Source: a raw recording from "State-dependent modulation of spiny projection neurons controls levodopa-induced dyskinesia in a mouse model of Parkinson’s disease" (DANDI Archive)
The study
The authors image acetylcholine release evoked by an electrode in acute sagittal slices of dorsolateral striatum from unlesioned, 6-OHDA-lesioned and lesioned, levodopa-treated mice, and ask how these states affect release and its control by dopamine D2 receptors.

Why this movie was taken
It is one of many recordings collected to compare these states, drugs and stimuli; nobody chose it for what it shows. The slice is from a wild-type male C57BL/6J mouse with a one-sided 6-OHDA lesion and no levodopa. Two-photon imaging of virally expressed GRAB-ACh3.0, which brightens with extracellular acetylcholine. Four columns, separate trials at one site (the field can shift): no drug, 50 nM dopamine, 10 µM quinpirole (D2 agonist), 10 µM sulpiride (D2 antagonist); columns 2-4 were filmed 25, 47 and 65 min after the first; washout not stated. Top: fluorescence. Bottom: dF/F, -10% (black) to +55% (white), more heavily smoothed. 75 frames, 0-14.77 s, scanned line by line over 0.2 s each; 20 pulses at 20 Hz from 4.9 to 5.9 s, electrode about 200 µm away, out of view. Pixels 0.173 µm. No motion, bleaching or detector-background correction.

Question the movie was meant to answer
Does sensor fluorescence change around the burst, when and where, and does this differ between bath conditions?

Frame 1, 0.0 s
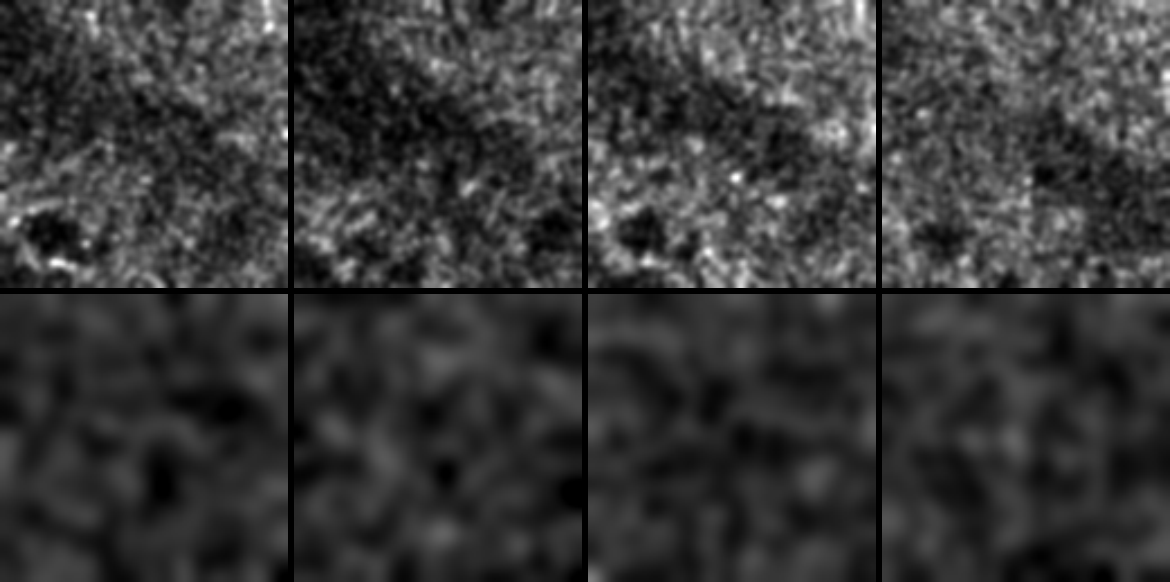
The tissue is dorsolateral striatal neuropil, where sparse cholinergic interneurons spread dense axons among spiny projection neurons. GRAB-ACh3.0 on cell membranes reports the acetylcholine those axons release, and acetylcholinesterase normally clears it quickly. Many cholinergic interneurons fire spontaneously in slices, so baseline probably includes some tonic transmitter. In other work, dopamine acting on their Gi-coupled D2 receptors slows firing and reduces release. A 6-OHDA lesion kills dopamine axons, so if this slice is from the lesioned side, little endogenous dopamine should remain to apply that brake. The burst will test how much acetylcholine the axons release, and the drugs whether D2 receptors still restrain it: dopamine and quinpirole should reduce release if they do, while sulpiride should raise it only if some D2 tone persists.

Now, about five seconds before the burst, the tissue is at rest. Sensor-bearing membranes give a grainy mesh around a dim diagonal band, perhaps an axon bundle or vessel, and a rimmed dark hole, probably an unlabelled soma or large process. dF/F sits near zero in all four trials, its faint patches consistent with noise rather than local release. That hides any difference in tonic acetylcholine, because each trial is scaled to its own baseline, and the shifted tissue in the dopamine and sulpiride trials makes raw brightness a poor comparison.

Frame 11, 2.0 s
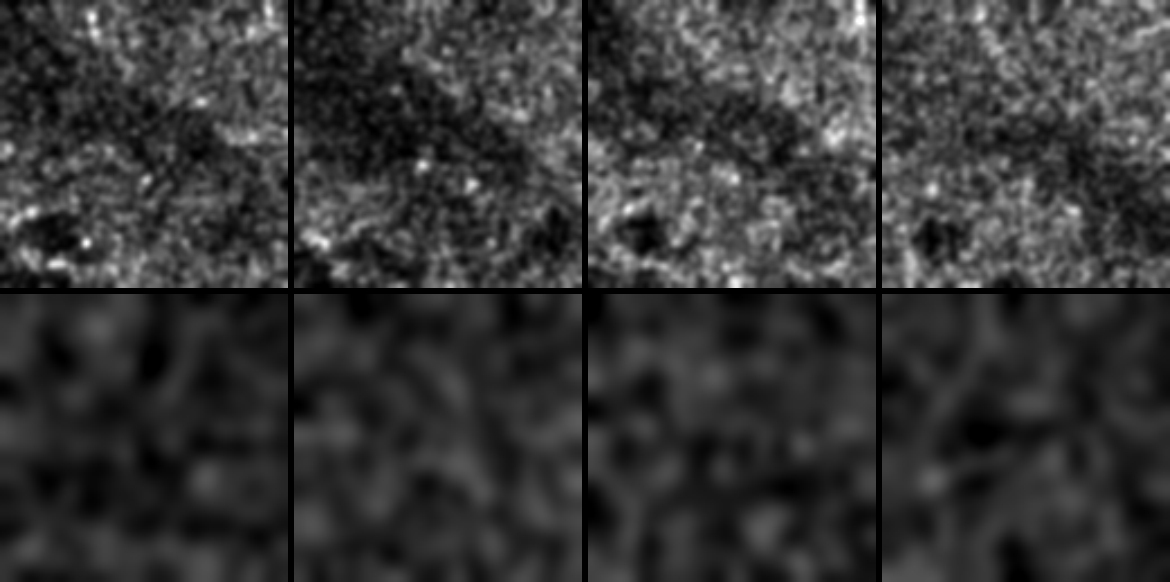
The striatal neuropil stays at rest in all four trials, with no spontaneous acetylcholine event large enough to see. The dF/F patches change place and shape from one scan to the next, and none persists, spreads or decays as a release site should, so they are best read as noise. The membrane-rich rim of the dark hole and the dim diagonal band hold their places within each trial. The bright point beside the hole without drug varies in brightness but stays put, suggesting a fixed piece of sensor-bearing membrane rather than repeated release.

Cholinergic interneurons may still be firing. Known from other slices, their pacemaking is slow and poorly synchronised between cells, so release from scattered axon sites, quickly hydrolysed by acetylcholinesterase, would probably average into a steady background at 0.2 s per scan. This quiet baseline gives the coming burst a clear reference, but says nothing yet about D2 control of evoked release.

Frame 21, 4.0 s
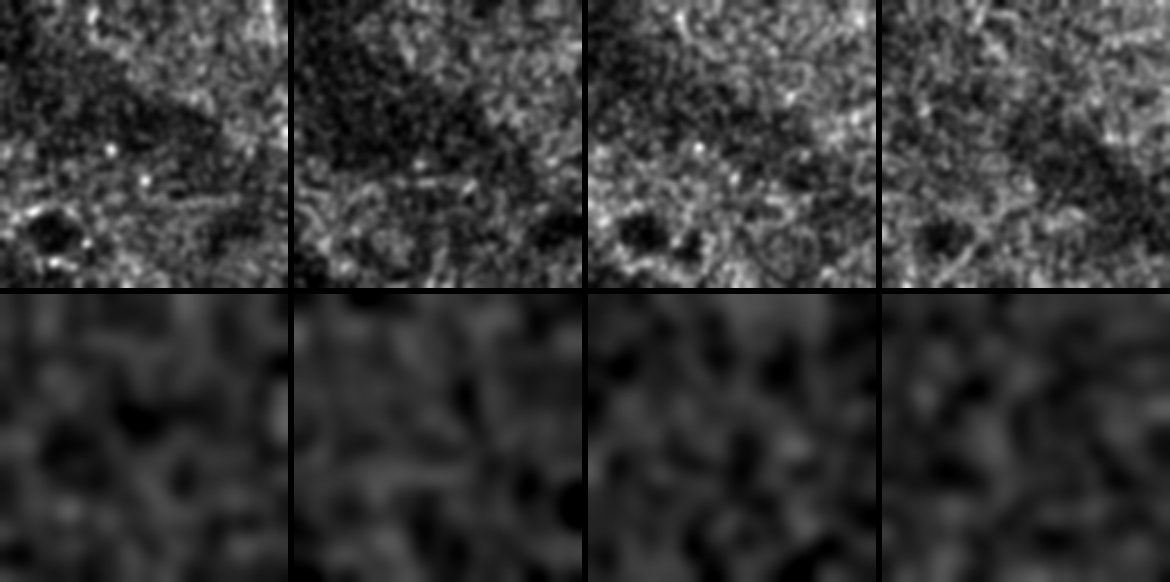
The striatal neuropil shows no visible change in extracellular acetylcholine in any of the four trials, and the burst is still about 0.9 s away. The brief dF/F patches, including those in the quinpirole trial, come and go between scans without spreading or decaying as a release site would, while the dim band and the dark hole stay in place.

The absence of a field-wide rise or dip also argues against a large synchronised burst or pause among the cholinergic axons here. Tonic release and hydrolysis by acetylcholinesterase are probably in balance over these seconds. Any drug effect on tonic acetylcholine would have developed during bath exposure before filming, so it would be absorbed into each trial's baseline; equal resting dF/F does not mean equal acetylcholine.

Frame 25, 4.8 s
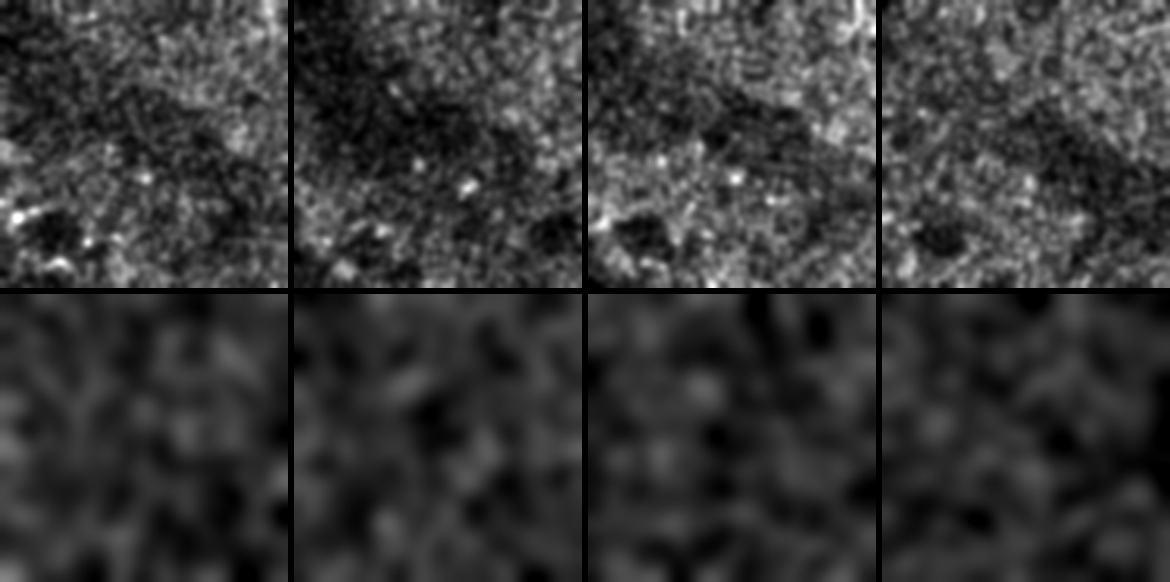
Extracellular acetylcholine still shows no visible rise above rest in any of the four trials, so the cholinergic axons have yet to produce a detectable evoked release. The field-wide GRAB-ACh3.0 change is within about 1.5% of rest in every trial, and the dF/F patches remain within the scan-to-scan flicker seen since the start.

The first pulse is due at about 4.9 s, and this scan, which takes 0.2 s, either ends just before it or catches at most its first moments. No straight-edged part of the field is brighter than the rest, in any direction, so there is no sign that any of the tissue was scanned after release began. That does not mean release failed, because GRAB-ACh3.0 needs time to bind acetylcholine and brighten.

A bright point above and beside the dark hole sits in the same place relative to it without drug and in quinpirole, filmed 47 minutes apart. This supports a fixed sensor-rich membrane rather than a release site. D2 control of evoked release remains untested.

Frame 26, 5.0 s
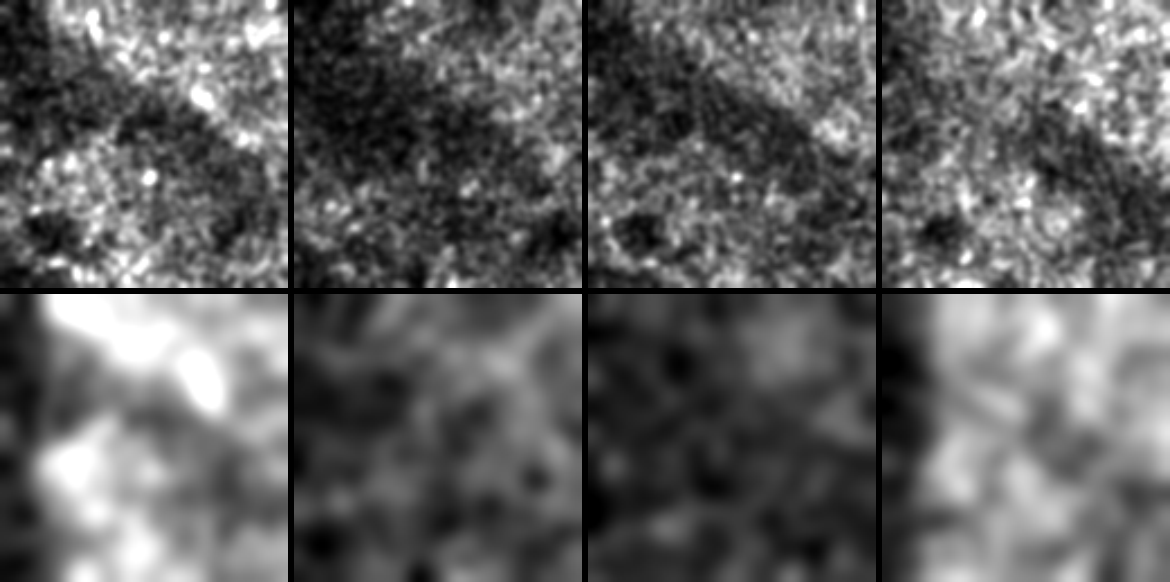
The cholinergic axons have released a burst of acetylcholine, which D2 receptors appear to restrain strongly when activated. Without drug, GRAB-ACh3.0 brightens across most of the neuropil, exceeding +55% along the upper border of the dim band and near the dark hole. In tissue scanned after onset, the mean rise is about 35% without drug and 30% in sulpiride, against 12% in dopamine and 5% in quinpirole. Gi-coupled D2 receptors on cholinergic axons probably reduce calcium entry and vesicle release. Recovery in sulpiride, filmed last, argues against simple rundown, but its failure to exceed the no-drug response gives no sign of D2 tone here, though field shift and trial order limit that comparison.

The straight dark left margin crosses different tissue, so it probably marks lines scanned before release; the scan then runs left to right, and position also encodes time. Read this way, acetylcholine nears its peak within about 30-40 ms without drug and in sulpiride, so the first pulse supplies most of the rise. In dopamine and quinpirole the signal is instead strongest in the last-scanned half, as if release builds over several pulses, although that tissue might also respond better.

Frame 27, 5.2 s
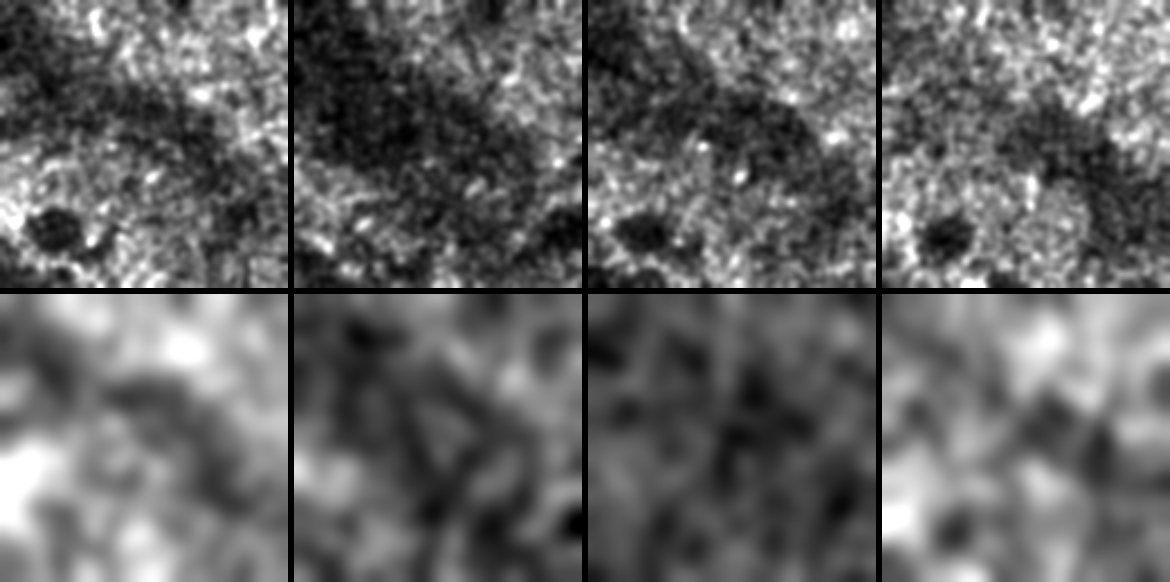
The cholinergic axons are still being driven at 20 Hz, yet extracellular acetylcholine is no longer climbing without drug or in sulpiride. In the same tissue, the GRAB-ACh3.0 rise has slipped from about 35% to 28% without drug and from 30% to 25% in sulpiride. Later pulses do sustain it, since single-pulse trials in other lesioned slices of this dataset lose about two thirds or more of the rise by the next scan, but each probably releases less. Vesicle depletion could explain this, as could muscarinic autoreceptors, which reduce striatal release (PMC11865219) though M4 autoreceptor function is reported to weaken after dopamine loss (PMC11578179).

With D2 receptors activated the response behaves differently: it is small but still building. Quinpirole climbs from 5% to 8%, and dopamine levels off near 12% as tissue scanned early in the last scan roughly doubles. Axons that release little on the first pulse probably keep more vesicles for later ones, so D2 activation restrains the onset more than the later burst.

The formerly dark left margin now responds, supporting the view that it was scanned before release. The neuropil beside the dark hole is strongly bright without drug and in sulpiride, suggesting a repeatable local difference in release or sensor, though it is scanned early. The band's small dF/F may partly reflect uncorrected background.

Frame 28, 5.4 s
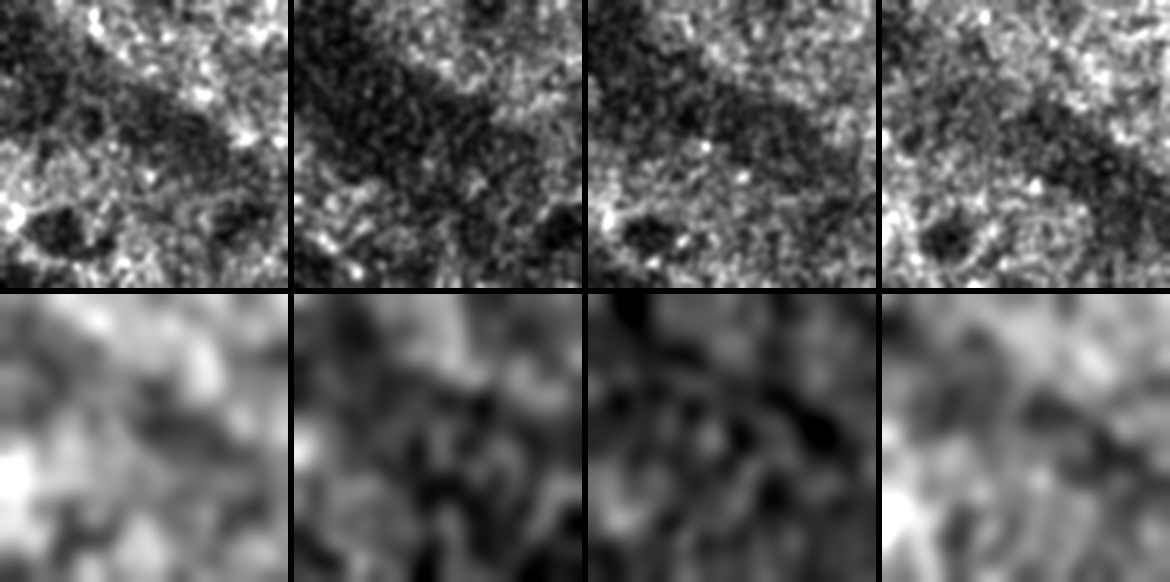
The cholinergic axons are about halfway through the train, yet extracellular acetylcholine is sagging rather than building up. Without drug and in sulpiride, GRAB-ACh3.0 stays well above rest across the neuropil but is slightly dimmer overall, as expected if each new pulse now releases less than acetylcholinesterase removes. The sensor's own unbinding probably slows the visible fall, so transmitter may be dropping faster than the signal.

The neuropil beside the dark hole stays near the top of the range in both trials. Because it is still bright a full scan later, being scanned nearer the peak, as I suggested at 5.2 s, cannot be the main reason; denser release sites or better local sensor signal is likelier.

With D2 receptors activated, the small response has passed its peak but has not gone: dopamine is still near 9% and quinpirole near 4%. Quinpirole keeps its clearest signal beside the dark hole, the site that responds best without drug, so some release escapes D2 restraint there. Its darkest patches lie in the sensor-poor band, and the stimulus has begun to displace the tissue by a few tenths of a micrometre in all four trials, so they need not be acetylcholine dips. Sulpiride still does not exceed the no-drug response, so D2 tone remains undemonstrated.

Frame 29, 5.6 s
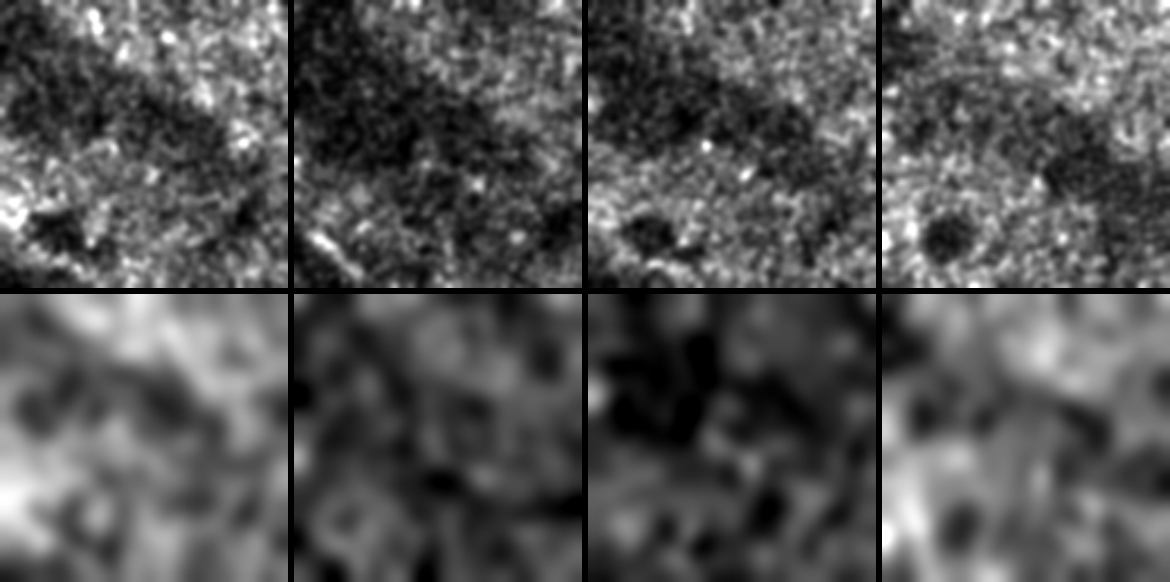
The cholinergic axons are still under 20 Hz drive, yet extracellular acetylcholine is now falling faster, so a rise that took less than one scan gives way to a slower decline. Without drug and in sulpiride, GRAB-ACh3.0 has dropped by about a fifth since the last scan, to about 21% and 19%, but is still well above rest. Each later pulse probably releases less, while continued release keeps acetylcholinesterase from clearing the signal entirely. The neuropil beside the dark hole remains the strongest spot in both trials, further supporting a lasting local difference in release or sensor.

In dopamine, the brighter neuropil above the band has weakened, and the margin spot, strong at both 5.2 and 5.4 s, has largely faded. Two scans at that strength exceed resting flicker, so it was probably a brief local response that failed to last through the train. The thin oblique process there is bright in raw fluorescence without a matching dF/F peak, and the tissue is displaced by about 0.3 µm, which suggests sensor-rich membrane moving into the scan rather than a release site. Quinpirole is close to rest. That only 50 nM dopamine suppresses the response so strongly suggests sensitive D2 receptors, but showing lesion-induced supersensitivity would need unlesioned tissue.

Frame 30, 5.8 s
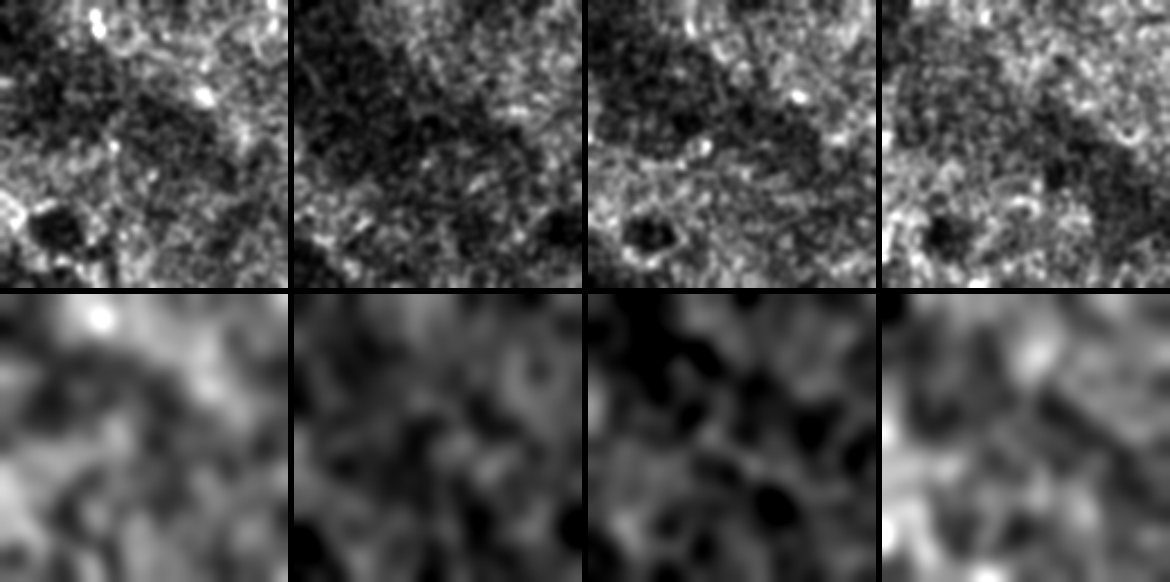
The cholinergic axons are receiving the last pulses of the train, and acetylcholine continues its decline rather than building up. Without drug, GRAB-ACh3.0 is down to about 17%, roughly three fifths of its peak; in sulpiride it is about 16%, two thirds of its peak, so the D2 antagonist does not visibly prevent the sag. That favours a D2-independent cause, such as vesicle depletion or muscarinic autoreceptors, though sensor desensitisation remains possible. At two unlesioned sites in the same dataset, the no-drug signal had fallen to about a quarter of its peak or less by this stage, while sulpiride kept half to three quarters. The slow sag here therefore fits a slice in which dopamine released during the burst no longer applies a D2 brake. The new dF/F peak above the band without drug lies on membrane already bright in raw fluorescence, and one scan cannot separate extra release there from flicker.

Quinpirole is near rest and dopamine only about 4% above it, so late pulses have not overcome D2 restraint. The oblique process in dopamine has dimmed sharply and its surroundings have fallen to low dF/F; the small tissue displacement or noise is likelier than a local acetylcholine dip.

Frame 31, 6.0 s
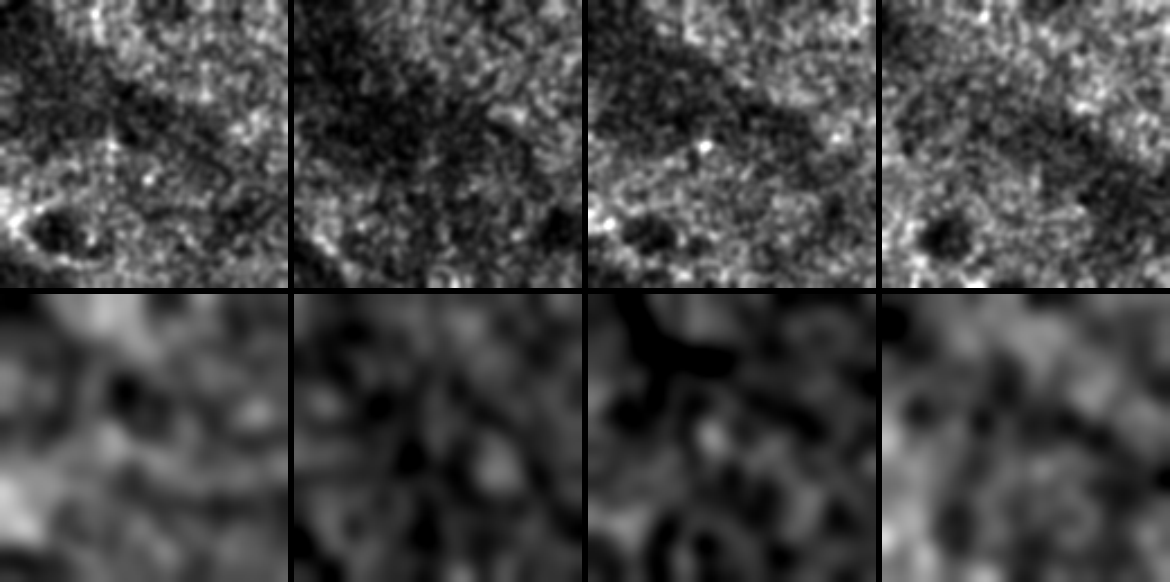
The cholinergic axons have probably just stopped being driven, and acetylcholine is starting to clear. Without drug and in sulpiride, GRAB-ACh3.0 falls by about two fifths in this one scan, to about 11% and 10%, yet remains above rest. This is the largest scan-to-scan drop so far and clearly exceeds the earlier sag, as expected once pulses no longer replenish the transmitter that acetylcholinesterase removes. It also shows that the late pulses, although weakened, were still releasing acetylcholine.

The neuropil beside the dark hole dims in sulpiride but stays relatively high in both trials. It is scanned within tens of milliseconds of the last pulse, earlier than most of the field, so this need not mean slower clearance there. The peak above the band seen at 5.8 s without drug is gone from both raw fluorescence and dF/F, favouring flicker over extra release.

Dopamine and quinpirole are near rest across the field. Quinpirole's remaining bright spots beside the hole and below the band, and its dark patch in the band, have stayed in place over several scans. The tissue is still displaced by about 0.4 µm, so fixed membrane moving relative to its baseline position probably contributes. Neither trial shows a delayed or rebound release as the train ends.

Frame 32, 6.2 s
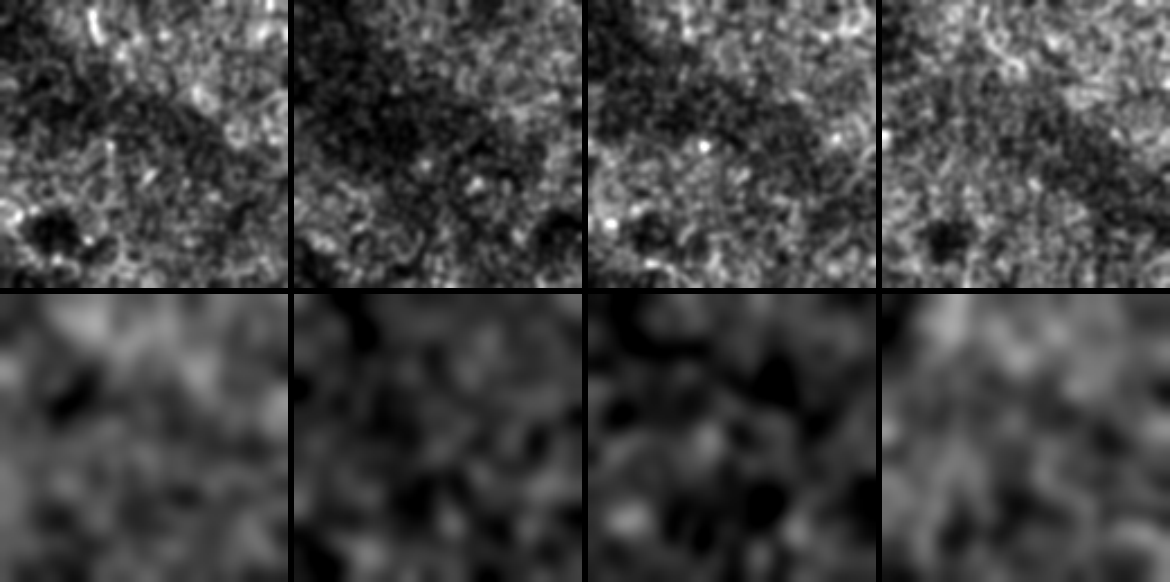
The cholinergic axons are no longer being driven, so acetylcholinesterase is probably clearing what remains of the burst. The steepest fall in GRAB-ACh3.0 signal is beside the dark hole, both without drug and in sulpiride, where the neuropil stayed brightest through the train and has now dropped almost to the level of its surroundings. Part of this is timing, because that margin was scanned just after the last pulse at 6.0 s and before most of the field. The spot may also have relied on continued release, as denser release sites would, but the scan order keeps this from being a firm distinction from better sensor signal.

Elsewhere the decline without drug is gentle, and the neuropil above the band stays raised in both trials. Single-pulse trials in this dataset dim by about two thirds or more within one scan, so sensor unbinding alone probably does not set this slower tail. Modelling puts acetylcholine clearance away from release sites at hundreds of milliseconds (PMC8878708), so transmitter spread by twenty pulses, or some residual release, probably prolongs it. Sulpiride, at about 10%, has not fallen since 6.0 s, but one scan cannot establish slower clearance.

Dopamine and quinpirole stay near resting flicker, with no delayed release.

